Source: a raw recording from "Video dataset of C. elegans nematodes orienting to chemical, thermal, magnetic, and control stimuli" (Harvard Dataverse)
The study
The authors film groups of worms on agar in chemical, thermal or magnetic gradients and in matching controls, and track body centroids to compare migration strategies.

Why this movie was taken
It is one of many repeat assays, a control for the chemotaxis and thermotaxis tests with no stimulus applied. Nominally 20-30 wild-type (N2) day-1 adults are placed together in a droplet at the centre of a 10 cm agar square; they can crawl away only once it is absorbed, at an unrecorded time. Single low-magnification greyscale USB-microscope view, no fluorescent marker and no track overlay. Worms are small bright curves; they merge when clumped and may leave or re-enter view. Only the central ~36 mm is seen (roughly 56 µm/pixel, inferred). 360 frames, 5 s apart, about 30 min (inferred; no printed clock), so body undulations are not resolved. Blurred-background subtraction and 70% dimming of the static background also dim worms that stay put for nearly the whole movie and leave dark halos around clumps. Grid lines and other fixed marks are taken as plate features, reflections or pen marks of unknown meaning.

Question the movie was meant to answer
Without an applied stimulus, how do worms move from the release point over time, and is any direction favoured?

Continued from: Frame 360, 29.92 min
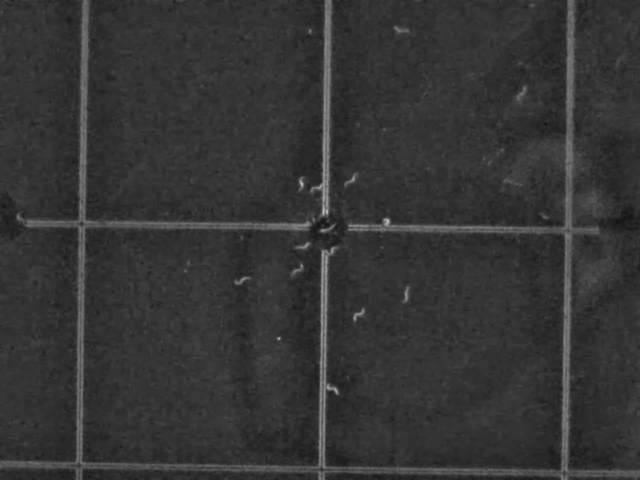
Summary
Each worm crawls by passing dorsoventral bends along its body, and its path depends on how it mixes forward runs, gradual steering and sharp turns. Escape had begun before filming: at 0.00 min about ten worms lay free around a dense clump, probably held by leftover liquid. The clump loosened by 3.75 min, and worms left in small groups, some already turning back. From about 12.5 min the group opened and reformed repeatedly, with a tangle at 15.00 min and separate bodies by 16.67 min, so liquid alone cannot explain the crowding.

Worms then looped outward and back at about 0.2 mm/s. Complete circles were traceable from about 13.4 min and occurred until the end; omega-like coils were clear at 21.09 min, and some long straight runs appeared from 23.00 min. This mixture resembles off-food local search described in other work (PMC4358340). Outer worms covered about 3 mm net in 30 s during the first half and about 5 mm in the last quarter, and the crowd near the spot thinned, but at 29.92 min many worms were still in view. No clear switch to wide-ranging search occurred; in other work only about half of worms show a single sudden switch (PMC12310198).

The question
The movie answers this partly. Worms leave gradually, over many minutes, and many turn back, so spread is much slower than their crawling speed would allow (loops from 13.4 min; thinner but persistent group at 29.92 min). Three other no-stimulus plates also kept worms at the release point throughout. No direction is favoured consistently. The left bias at 0.00 min faded by 3.75 min. The upper half then held two to four times more free worms than the lower until about 15 min, but the lower half held more from 17 to 21 min. The clump's upward lean may have caused the first excess, and single circling worms inflate such counts. "No preference seen" is weaker than "no preference exists": release times are unknown, worms merge, identities are inferred, animals cross the edges of view, and this is one plate. Pooled tracks from repeat controls are needed.

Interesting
1. The crowd re-formed after opening. Chance loops may suffice, but residue or attraction to other worms could add a pull; secreted indole ascarosides attract wild-type hermaphrodites in other work (PMC3254649). Returns are fairly certain; attraction is a guess. Test with single worms, a shifted empty droplet and simulated random search.

2. Worms circle with lasting, individual handedness. One probably turned counterclockwise from about 20 min to nearly the end, roughly a dozen loops 3–3.5 mm across at about 45 s each, with one interruption near 25.5 min; others made repeated clockwise loops (13.4–16 and 21.2–23.8 min). Among tracked worms away from the spot, the turning sense in one 30 s stretch matched the next in 87% of cases. Unequal dorsal and ventral bending could cause this, with the sense set by the side a worm lies on. Persistence is fairly certain; its cause is untested. High-resolution tracking that scores vulva side would test it.

3. The worm below left of the spot never crawled away but was not truly fixed. It held position until about 13 min, then crept nearly 1 mm toward the spot, mostly by 23.6 min, tilting and partly straightening. Neighbours touched it repeatedly, so it may have been nudged, or it may be injured or lethargic. Drift is fairly certain if it is one animal; its cause is unknown. Close-up filming, a touch test and later recovery on food would distinguish these.

